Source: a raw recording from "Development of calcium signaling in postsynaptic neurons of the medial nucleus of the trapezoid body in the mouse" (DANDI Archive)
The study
The authors image calcium in neurons of the MNTB, an auditory brainstem relay whose cells are each driven by a giant glutamatergic synapse, the calyx of Held. Slices come from mice aged one day to three weeks, spanning hearing onset at about day 12; receptor agonists or trains of electrical stimuli are given.

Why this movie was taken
It is a run with DHPG, an agonist of group I metabotropic glutamate receptors, that also tests the blockers MPEP (an mGluR5 antagonist) and 'LY' (compound not spelled out; perhaps an mGluR1 antagonist). Mouse, postnatal day 14, sex not recorded. Widefield GCaMP fluorescence, brighter when calcium rises. Left: fluorescence at fixed contrast, not bleach-corrected. Right: dF/F against the first 40 s, roughly bleach-corrected; dark grey is no change, black -6.9%, white +20.7%. Motion is not corrected, so paired light and dark edges suggest tissue movement; slowly darkening cells may be bleaching; bands or uniform shifts may be optical. 100 frames, one in 4 raw frames, about 12 s apart, 0 to 1191 s; brief events may be missed. Drug times, order, doses and scale are not recorded.

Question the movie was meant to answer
Does calcium in MNTB neurons at this age change during a run with DHPG and the blockers, and if so in which cells and when?

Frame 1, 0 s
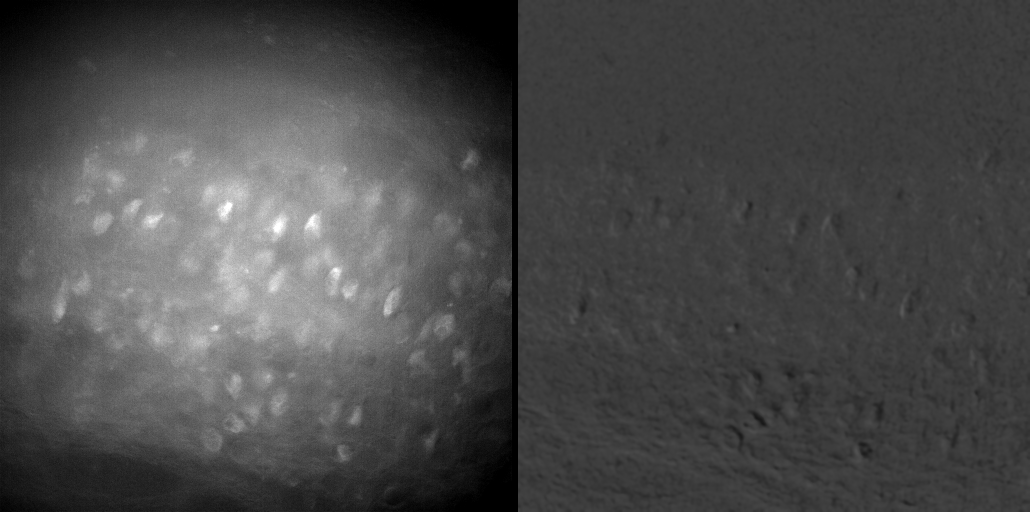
The MNTB is a relay of inhibitory principal neurons in the auditory brainstem. Globular bushy cells of the opposite cochlear nucleus each drive a neuron here through a calyx of Held, whose glutamate opens AMPA and NMDA receptors to trigger a precisely timed spike, and the neurons then release glycine onto their targets. Beside this fast route, glutamate can act on group I metabotropic receptors, mGluR1 and mGluR5, which in other neurons couple through Gq and phospholipase C to IP3, releasing calcium from the endoplasmic reticulum and often bringing in more across the membrane. DHPG activates both subtypes; MPEP should remove the mGluR5 share, and LY perhaps the mGluR1 share. At P14, just after hearing onset, the question is how much of this pathway these neurons retain.

At the start the neurons appear to be at rest. Dozens of compact, rounded to oval somata, typical of principal cells, carry GCaMP, with out-of-focus neighbours glowing beneath them. A few are much brighter, which could mean higher resting calcium, more indicator or sharper focus. No soma stands out as a filled dF/F rise; the thin paired edges, strongest among the lower-lying cells, fit slight tissue movement within the baseline.

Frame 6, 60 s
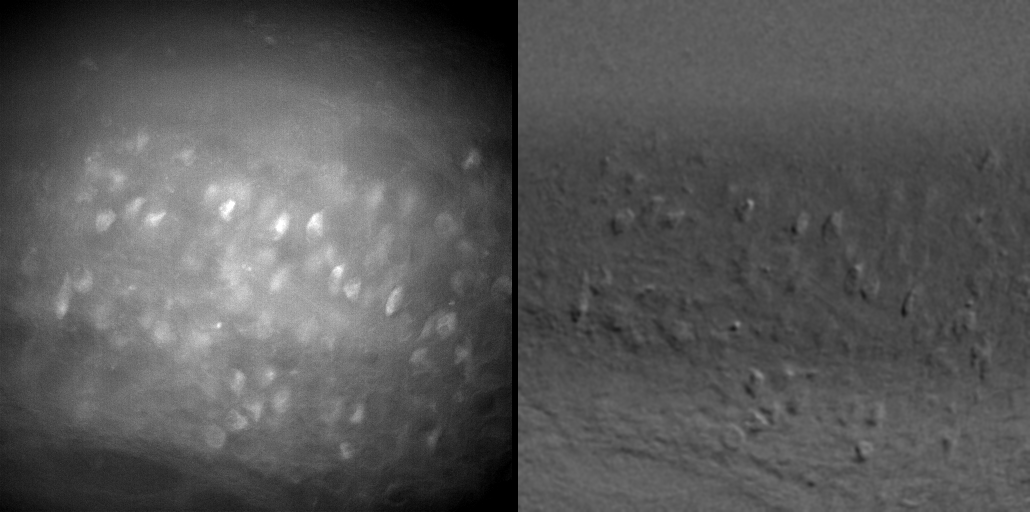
The principal neurons still show no calcium response I can separate from movement. Through the first minute the slice creeps steadily in one direction, carrying bright and dim somata together by a few pixels, so each gains a light edge on the leading side and a dark one on the trailing side. These pairs sharpen gradually from 36 to 60 s, whereas store release through Gq and IP3 should fill individual somata, probably at differing times and strengths. The lightening above and below the middle of the nucleus forms two straight-edged bands that cross cells and cell-poor tissue alike, and it came and went at 12 s, so it belongs to the imaging and not to any cell type. The neurons between the bands do not brighten with it.

Either DHPG has not yet reached the cells, or any early group I mGluR response is too small or brief to show here; without drug times, this quiet cannot be read as loss of the receptors at P14.

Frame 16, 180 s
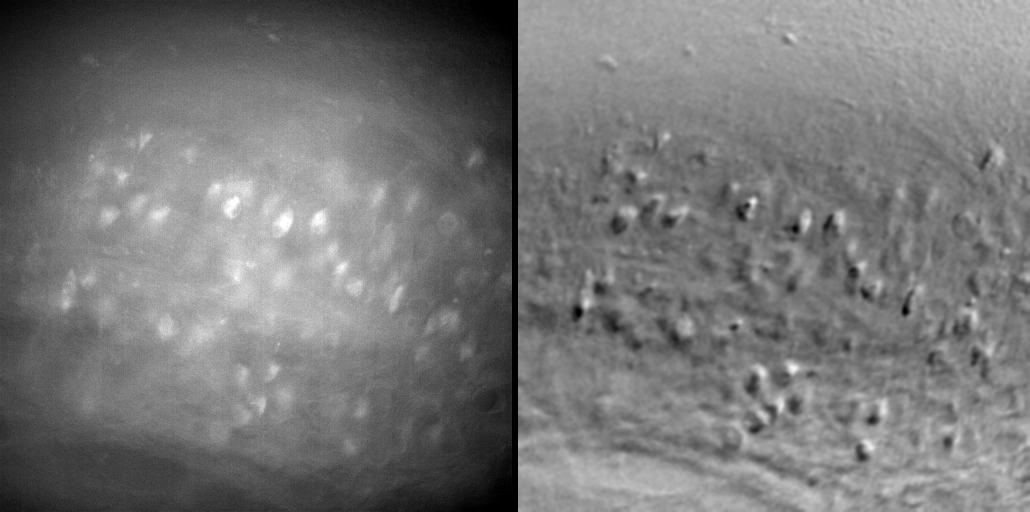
The principal neurons still give no clear calcium response of their own, but from about 132 s the whole nucleus begins to brighten, by roughly 4% at 180 s. Somata, the tissue between them and cell-poor tissue rise together, and the somata stand out slightly less sharply as they do, so this is not store release filling particular neurons. A change in illumination or focus is likelier; a diffuse calcium rise in neuropil or glia cannot be excluded. Straight-edged bands above and below the middle flicker on top of this, adding the extra lightening seen at 180 s.

The slice keeps moving in the same direction, deepening the paired light and dark edges, and probably also moves through the focal plane: several somata at the lower border soften and fade, while one at the lower left of the cell group gains a crisper outline and fine fibres appear among the cells. That soma brightens slowly, but with its edge sharpening and the tissue around it brightening too, I would read it as focus before IP3-driven store release.

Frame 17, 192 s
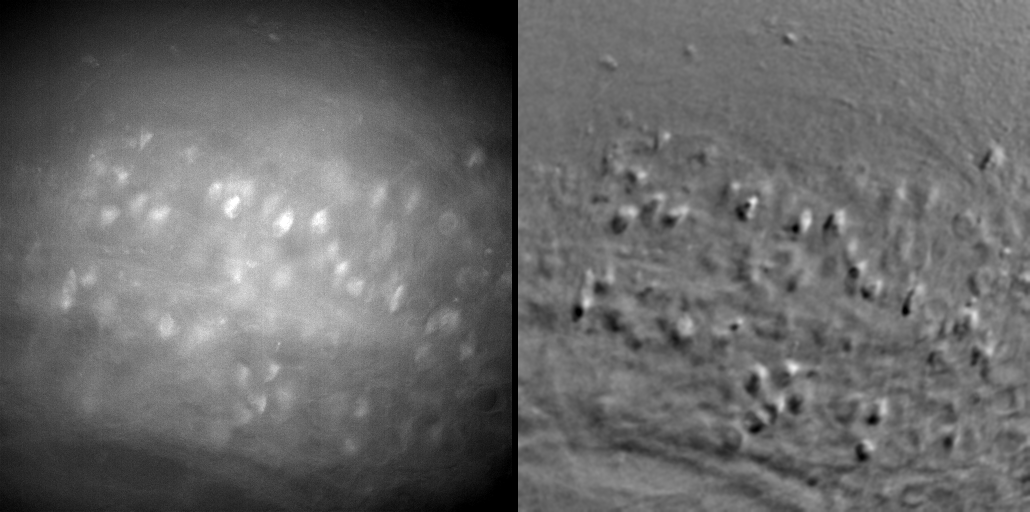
The principal neurons did not visibly change their calcium over these 12 s. The nucleus keeps the roughly 4% brightening it had gained by 180 s, in somata and surrounding tissue alike. Only the bands above and below the middle darken, and they do so along straight edges and by nearly the same fraction across somata and cell-poor tissue. That is imaging flicker; a calcium signal would follow cell bodies, neuropil or glial territories.

The paired edges on the somata are nearly unchanged, so the slice moved little in this interval. The lower-left soma that had slowly brightened stays modestly raised, with no new step, which tells too little to separate focus from a small sustained calcium rise. Without drug times, this quiet still does not show whether group I mGluRs are unstimulated, blocked or only weakly coupled to calcium at P14.

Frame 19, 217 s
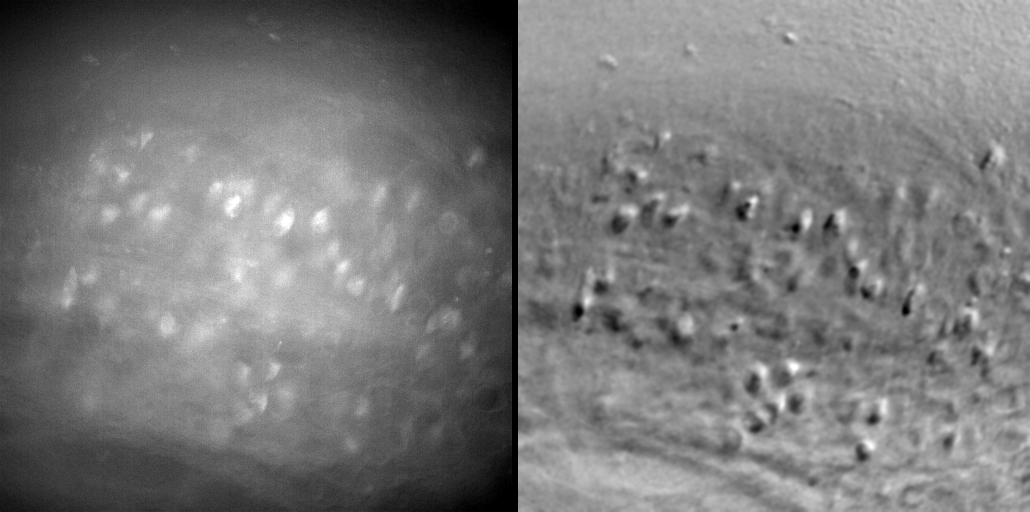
The principal neurons again show no calcium change I can detect. What returned by 217 s is the lightening of the two bands above and below the middle of the field, absent at 205 s. Between the bands, the somata keep the same paired edges, have hardly moved and hold the slightly raised brightness reached at 180 s; the lower-left soma stays modestly raised without a new step.

The bands have straight edges and brighten the lower neurons along with the cell-poor tissue around them, so they follow the imaging and not the anatomy. A glial or neuropil calcium response should be bounded by tissue and would not skip the middle of the nucleus every time. The nucleus does not darken here, so there is no falling calcium and no sign of a blocker acting.

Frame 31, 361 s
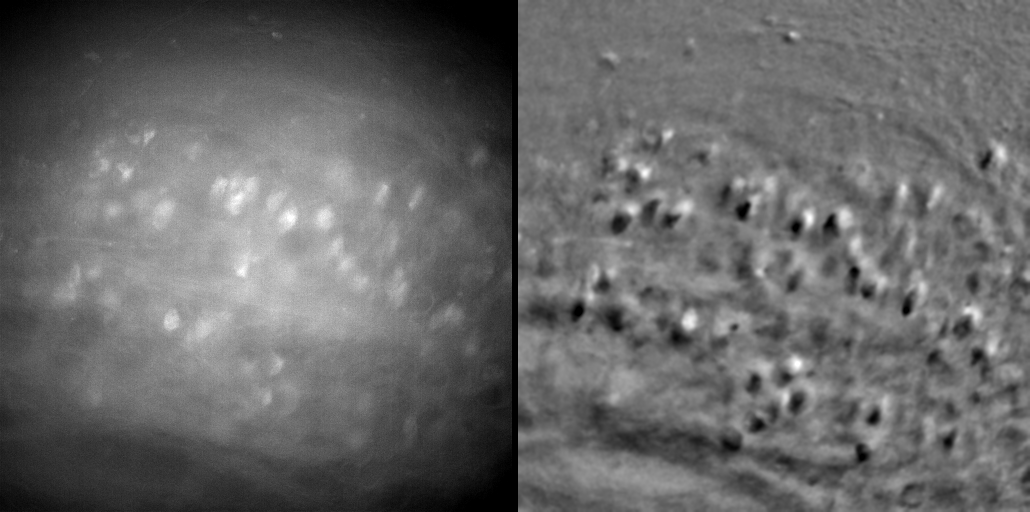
Most principal neurons still give no calcium response I can separate from movement, but the lower-left soma has brightened further, from a modest rise to a nearly filled one. It climbs gradually through these 144 s, without an abrupt onset or a decline. The nucleus as a whole also changes: its diffuse brightness peaks near 290 s and then falls by about 3% to 361 s, in cells and intervening tissue together. A response to DHPG in scattered neurons would not do this; a change in illumination or focus is likelier, though a diffuse neuropil or glial signal cannot be excluded.

A slow, sustained calcium rise, such as store release followed by calcium entry, could look like the lower-left soma. I still favour continuing focus drift: the soma's outline has sharpened and its section is shrinking, the blurred cell beside it is becoming more distinct, small somata at the upper left are crisper, and the elongated soma at the far left and several lower cells have faded. The dark sides deepen at a similarly slow pace and mark places that somata are leaving, which fits tissue movement better than falling calcium or a blocker. The banded flicker above and below continues without a matching somatic change.

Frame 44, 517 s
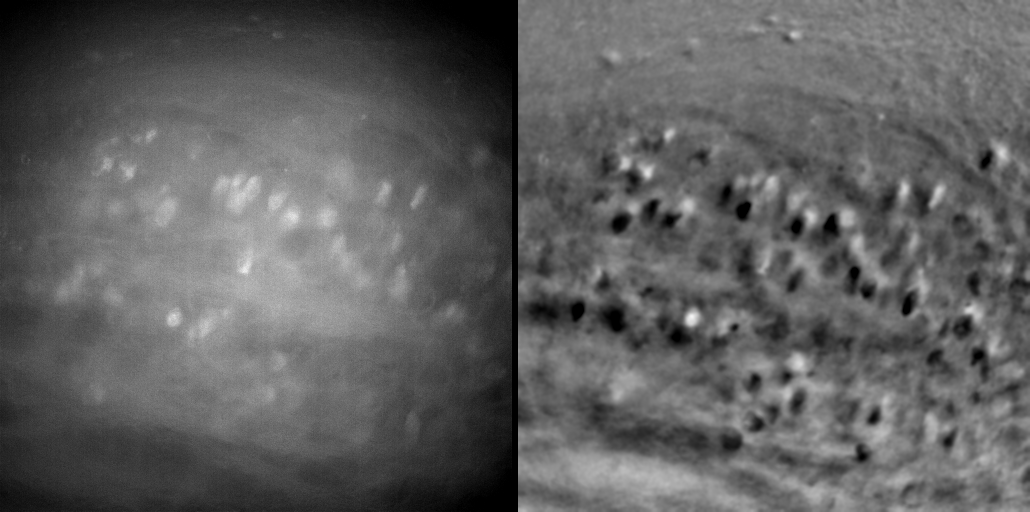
The principal neurons still show no calcium rise that stands apart from tissue movement, either as a group or one after another. The lower-left soma looks nearly level in dF/F through 517 s, but only because the whole field is dimming: against its surroundings it keeps climbing slowly, with no peak, decay or oscillation. As it does, its section in focus shrinks to a smaller, crisp profile, the cell beside it shows more internal detail, and a narrow central soma and one in the upper row have sharpened, while several lower somata have blurred. Cells gaining and losing definition together fit continued focal drift, now slower. A sustained calcium elevation in that one soma, from entry through the membrane or a slow calcium load in a stressed cell, cannot be excluded.

The whole slice dims by about 5% in raw fluorescence, cell-poor tissue included, so bleaching or a change in illumination is likelier than neurons lowering their calcium. The darker somatic edges therefore give no evidence of MPEP or LY acting, and there is no clear DHPG response yet for them to block.

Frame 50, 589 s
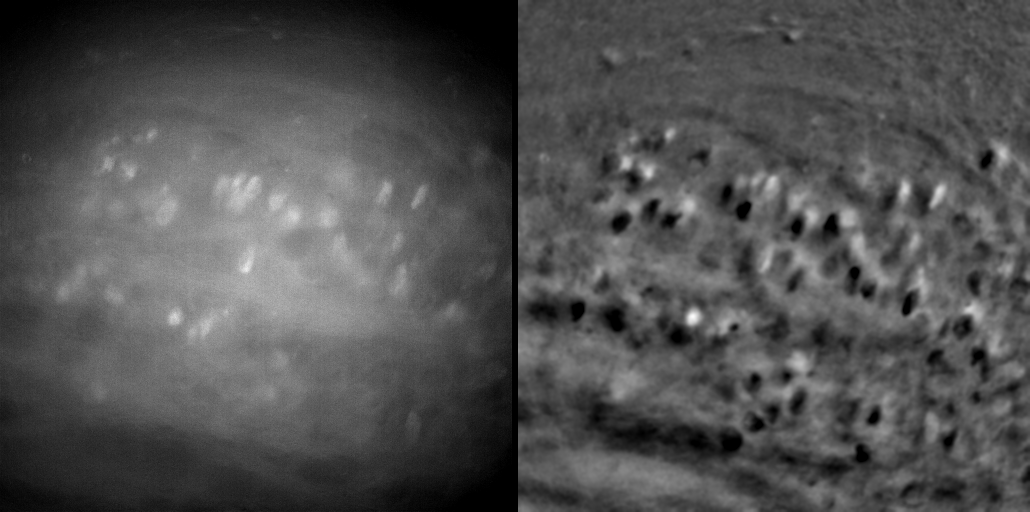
The principal neurons hold steady, with no new calcium rise in any soma from 517 to 589 s. Each cell keeps nearly the same dF/F pattern, so the tissue has almost stopped moving. That makes this a better stretch for detecting a response: a large, sustained rise through Gq and IP3 starting now should show as somata filling in, and none do. Small or brief rises could still be missed at 12 s sampling.

The lower-left soma stays bright, without decay or oscillation. Its plateau as drift stalls fits a focus change, though a steady calcium elevation would look the same.

The cell-poor tissue above and below the nucleus loses its lightening, mostly between 541 and 553 s, while the somata barely change. This is the same optical fluctuation seen earlier, so it should not be read as a blocker lowering calcium. Whether DHPG, MPEP or LY is present remains unknown.

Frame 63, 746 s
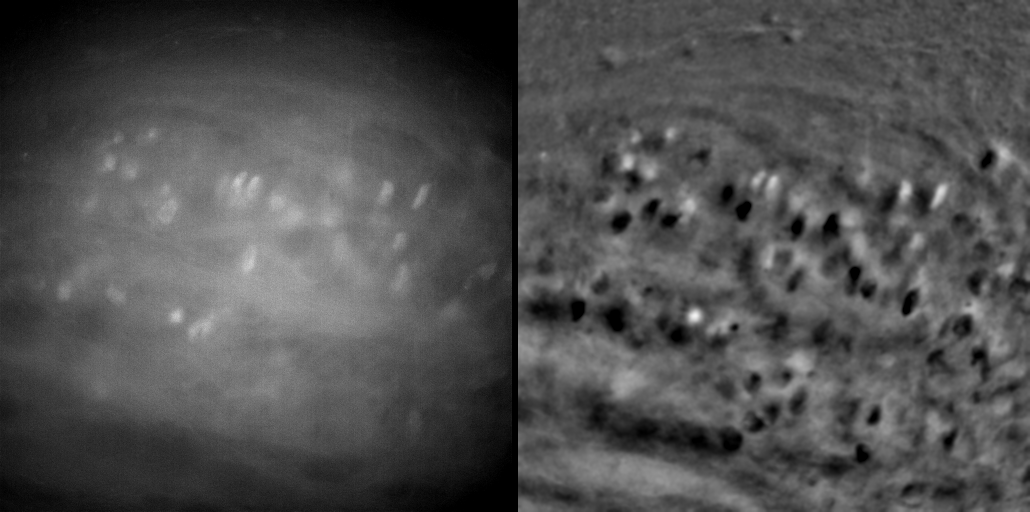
The principal neurons again show no calcium rise, alone or together, from 589 to 746 s. Their dF/F pattern is nearly fixed, and the few cells that change do so slowly while gaining or losing definition. A small soma at the right margin and one below the right end of the upper row become more compact, while several mid-nucleus neighbours blur. Slow focal drift therefore probably continues, even though sideways movement has almost stopped.

The lower-left soma stays bright, now more than six minutes after it filled, with no oscillation or clear decay. In other neurons, group I mGluR store release is often a transient or oscillating signal, so this plateau fits better focus more easily, though sustained calcium entry could also hold it there.

The cell-poor tissue lightens by 638 s and darkens again by 746 s without a matching somatic change, so this is neither DHPG acting nor a blocker reversing it. With no response established, MPEP and LY still cannot be judged.

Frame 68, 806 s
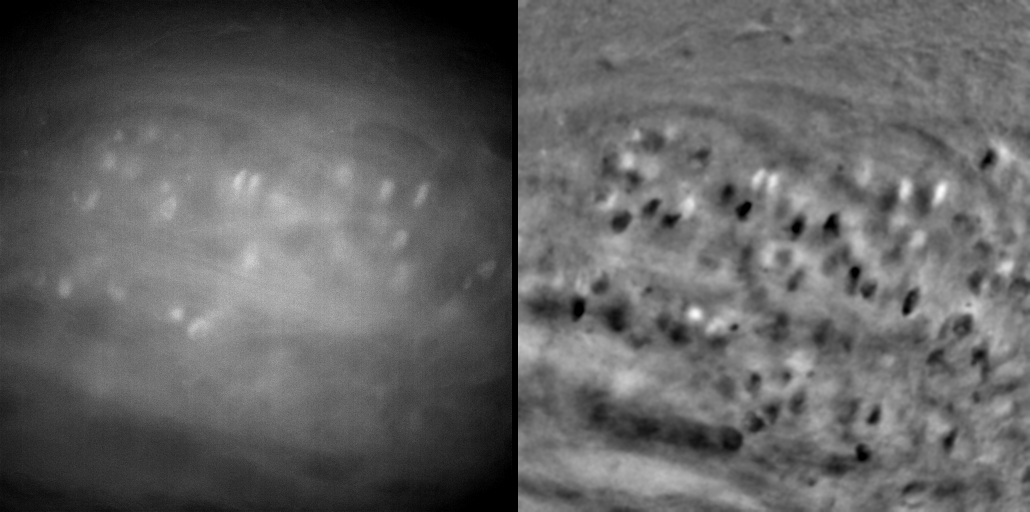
The principal neurons show no calcium response I can separate from focus between 746 and 806 s, but the tissue moves through the focal plane faster than in the preceding minutes, and the whole nucleus brightens by nearly 4%. The small somata at the upper left, the narrow central soma and the textured cell beside the lower-left soma lose definition, from about 758 s onward. Over the same interval, a soma at the left edge of the nucleus and small ones near the right margin become more distinct. The brightening spreads over cells, intervening tissue and cell-poor tissue alike. A Gq- and IP3-driven rise in principal neurons would brighten somata above their surroundings; here most lose contrast.

The lower-left soma hardly changes its own brightness, but it loses about a third of its contrast as its outline softens and the tissue around it brightens. That strengthens the focus explanation for its long plateau, although some calcium elevation could remain. It should not be taken as MPEP or LY reversing a DHPG response. The dark patches, which mostly mark where somata lay during the baseline, pale with the rest of the field. A diffuse neuropil or glial calcium rise could contribute to the brightening, but defocus at the same moment makes an optical cause likelier.

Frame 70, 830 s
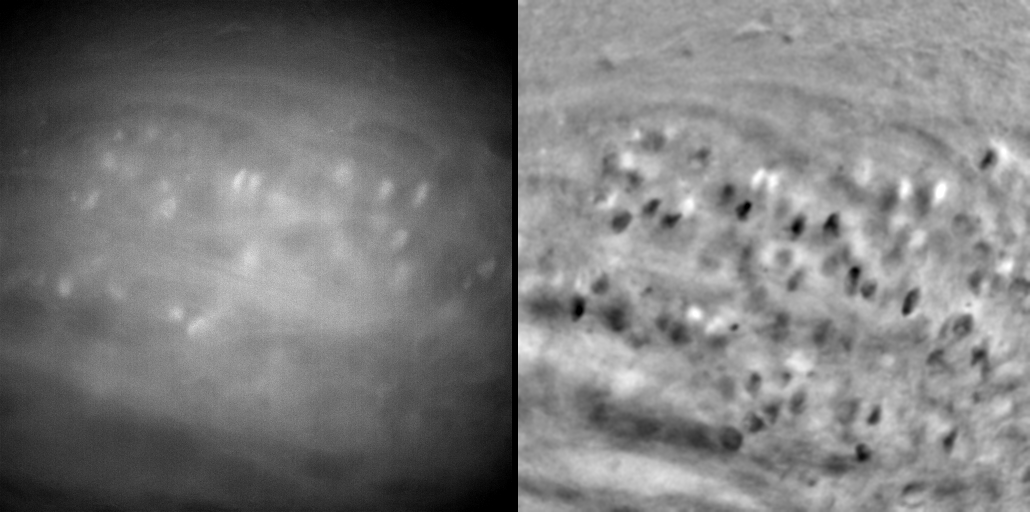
The principal neurons show no calcium rise of their own between 806 and 830 s, although the whole field brightens in two steps, by nearly another 4% through the nucleus and more in the cell-poor tissue above it. The tissue between the somata gains as clearly as anywhere, so somata lose contrast further, and the two close neighbours in the upper row and the lower-left soma look softer. The lower-left soma now reaches the top of the display range, so its dF/F can no longer show a gain. The dark patches left at former soma positions keep their places and shapes while paling with the rest. A Gq- and IP3-driven response should instead stand out inside particular neurons.

Diffuse calcium in astrocytes or neuropil deserves mention, because astrocytes strongly express mGluR5 in early postnatal brain [PMC8952801]. Still, the brightening crosses cellular and cell-poor tissue together and comes with loss of sharpness, so a change in illumination or focus is more likely. It shows neither DHPG acting nor a blocker being lifted.

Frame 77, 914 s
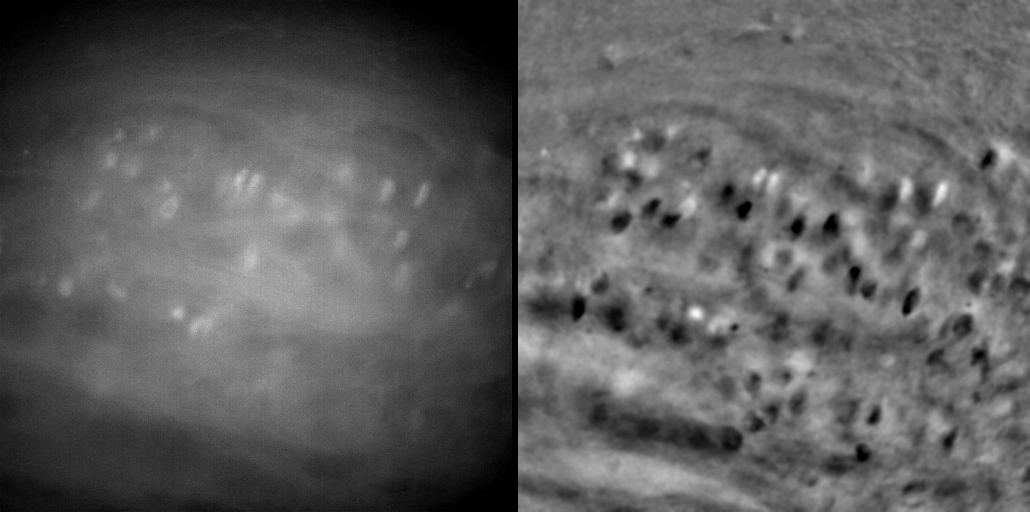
The principal neurons show no calcium response of their own between 830 and 914 s. Through 902 s the field stays bright, and soma and footprint keep their dF/F pattern while the bands above and below the nucleus flicker. Then, between 902 and 914 s, the whole field darkens in a single step, by about 7% through the nucleus. Somata, the tissue between them and the cell-free tissue above drop together, and the contrast of the cells shrinks in proportion, as when the excitation or the collected light falls; calcium leaving neurons would not take cell-poor tissue with it. A blocker ending a DHPG response should bring down the responding cells selectively, probably over several frames as it washes in.

The small upper-left somata and the lower-left soma are also crisper at 914 s than at 830 s, a sharpening that began by 902 s. The lower-left soma falls in raw fluorescence with the field but regains about a fifth of its contrast with its surroundings and is compact again. A soma that loses and recovers contrast along with its neighbours supports focus over sustained calcium entry. The step therefore says nothing about whether MPEP or LY is acting.

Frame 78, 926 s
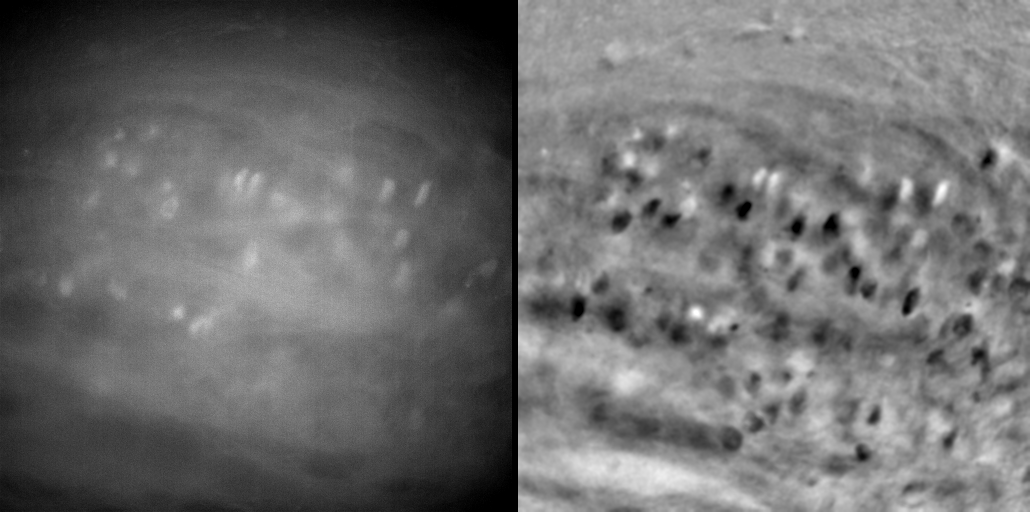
The principal neurons did not visibly change their calcium between 914 and 926 s. The field-wide darkening of the previous frame persists through the middle of the nucleus, where only about 1% of the 7% loss returns; somata keep their places, outlines and relative contrast there. A lasting loss shared by cells and surrounding tissue still fits a change in excitation or collected light better than calcium leaving the neurons or a blocker taking hold.

What brightens, by about 4%, is the pair of straight-edged bands above and below the middle, the same flicker as before. The lower band also pales a dark stripe below the lower-left neurons. In raw fluorescence this stripe is the border of the dim tissue beneath the nucleus, lying where brighter tissue and one soma were during the baseline, so its paling reports nothing about calcium. The lower-left soma stays compact and bright without a new step. There is still no identifiable DHPG response against which to judge MPEP or LY.

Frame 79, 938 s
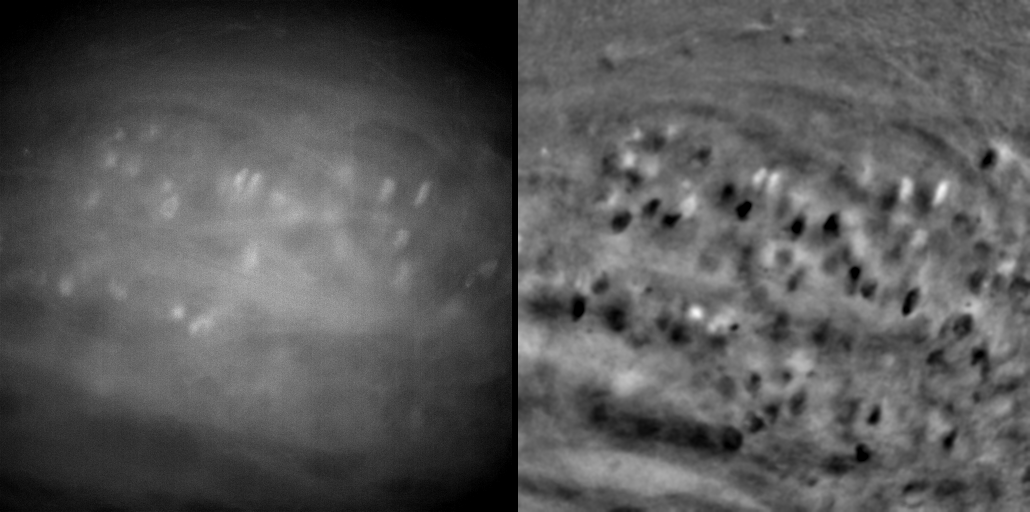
The principal neurons did not visibly change their calcium between 926 and 938 s. The bands above and below the middle darken again, by about 5%, along with the dark border stripe below the lower-left neurons, while the middle of the nucleus loses less than 2%. The bright upper-row pair, the lower-left soma and the dark patches left by moved cells all keep their outlines and their contrast with nearby tissue, so focus and position held steady too.

Two processes are therefore separable: a banded flicker that reverses within one sampling interval, and a lower overall light level in the nucleus that has lasted since 914 s. Calcium in neurons or glia should not rise and fall in straight bands, and a blocker washing in would be unlikely to act, reverse and act again this quickly. The steady somatic pattern gives no sign of a DHPG response starting or ending, so MPEP and LY remain untested by what is visible here.

